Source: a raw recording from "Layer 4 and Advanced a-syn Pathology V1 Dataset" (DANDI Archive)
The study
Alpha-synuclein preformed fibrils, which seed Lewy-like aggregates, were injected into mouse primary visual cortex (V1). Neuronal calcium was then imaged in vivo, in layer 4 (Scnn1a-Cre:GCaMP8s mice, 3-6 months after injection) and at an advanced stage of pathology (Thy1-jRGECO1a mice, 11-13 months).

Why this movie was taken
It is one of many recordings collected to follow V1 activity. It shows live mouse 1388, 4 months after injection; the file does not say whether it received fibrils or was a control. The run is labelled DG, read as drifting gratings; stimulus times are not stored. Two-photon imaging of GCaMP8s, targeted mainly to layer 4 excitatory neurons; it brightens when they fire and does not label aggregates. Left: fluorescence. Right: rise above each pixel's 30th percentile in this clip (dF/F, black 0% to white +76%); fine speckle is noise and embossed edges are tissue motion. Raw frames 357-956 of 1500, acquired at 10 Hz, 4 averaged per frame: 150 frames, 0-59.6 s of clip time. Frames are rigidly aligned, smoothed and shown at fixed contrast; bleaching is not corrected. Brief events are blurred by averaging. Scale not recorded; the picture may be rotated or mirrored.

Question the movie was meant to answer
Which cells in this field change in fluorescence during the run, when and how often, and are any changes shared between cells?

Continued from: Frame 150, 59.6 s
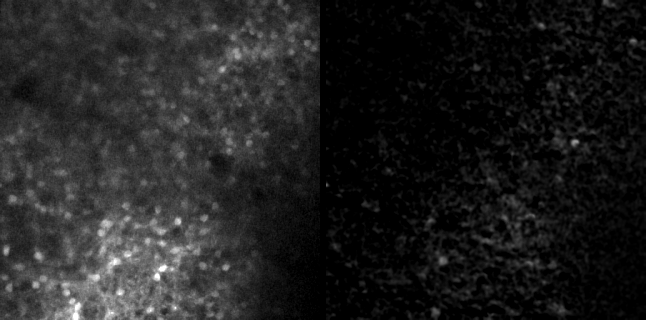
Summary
Layer 4 excitatory neurons relay thalamic visual input through recurrent local circuits. Spiking admits calcium, which brightens GCaMP8s until it is cleared. Here, small changing sets of neurons fired against a diffuse signal, probably from dendrites and axons, that rose and fell about every 4 s. A neuron at the dense patch's margin was at the ceiling from 0 s, weakened by 8.8 s, and fired a second long bout at 10-13.6 s. Activity peaked at 10-11.2 s, when the diffuse signal was highest and some twenty neurons stood out. Diffuse peaks fell near 2.4, 6.8, 10-11, 14.0, 18.4, 22.4, 26.4, 30.4, 34.8 (weak), 38.8, 42.4 (weak), 46.0 and 50.0 s, with deep troughs between many of them. Others, at 32.8, 40.4 and 52 s, fell off that beat. Some neurons outlasted the rises, such as the edge neuron at 27.2 s; others fired during troughs. Far fewer cells fired strongly after 20 s, apart from a revival at 48-52 s, and from 53 s layer 4 was nearly quiet with only weak rises.

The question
The movie answers partly. About 85 of some 200 candidate cells stood clearly above their surroundings for at least two frames, some perhaps through motion. Clear cases are the margin neuron (0-8 s and 10-13.6 s), the cell beside the vessel-like gap (repeatedly, 6-31 s), an edge neuron (about 26-27.6 s), two different sparse-tissue neurons (22 and 30.4 s) and a flank neuron (29.6, 32.8, 40.4 and 48.4-53 s). Some changes are shared: groups overlap at 0.8, 10.0, 22.4 and 28.8 s, and broad rises span the field. The 4 s beat makes repeated gratings the likeliest source of most broad rises, but visual tuning cannot be judged without stimulus times. Nothing here reveals whether the mouse received fibrils.

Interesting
1. The diffuse signal beats at about 0.25 Hz, which carries roughly half its variance. The same frequency appears in grating runs from two other mice but not in a spontaneous run of this mouse, so a stimulus is likelier than an arousal rhythm. Another grating run of this mouse shows it only weakly, so brain state or motion may mask it. In layer 2/3 of V1, neuropil responds reliably to moving gratings (PMC5519560). Resting somata kept their contrast during most rises, which argues against focus, and the rises differ between regions, which argues against a common brightness change. I am fairly sure of the rhythm, moderately of its cause. Stimulus times, pupil and running records would test it.

2. Some neurons stay raised for seconds: the margin neuron twice, and the edge neuron around 26-28 s. Sustained or repeated spiking is likeliest, but slow calcium clearance is possible, and the display ceiling hides changes within a bout. Targeted electrical recording would separate the two, and comparing decay times between fibril and control mice, with phospho-synuclein staining of the same cells, would test a link to pathology.

3. Neighbours rise together, then diverge (0.8-3.2 s, 10.0-12.4 s), and two flank cells fire together near 29, 40.4 and 49 s, both in a trough and during rises. This suggests shared local input with cell-specific durations. I am moderately sure. Neuropil-corrected correlations against distance, repeated gratings and silencing of thalamic input would test it.

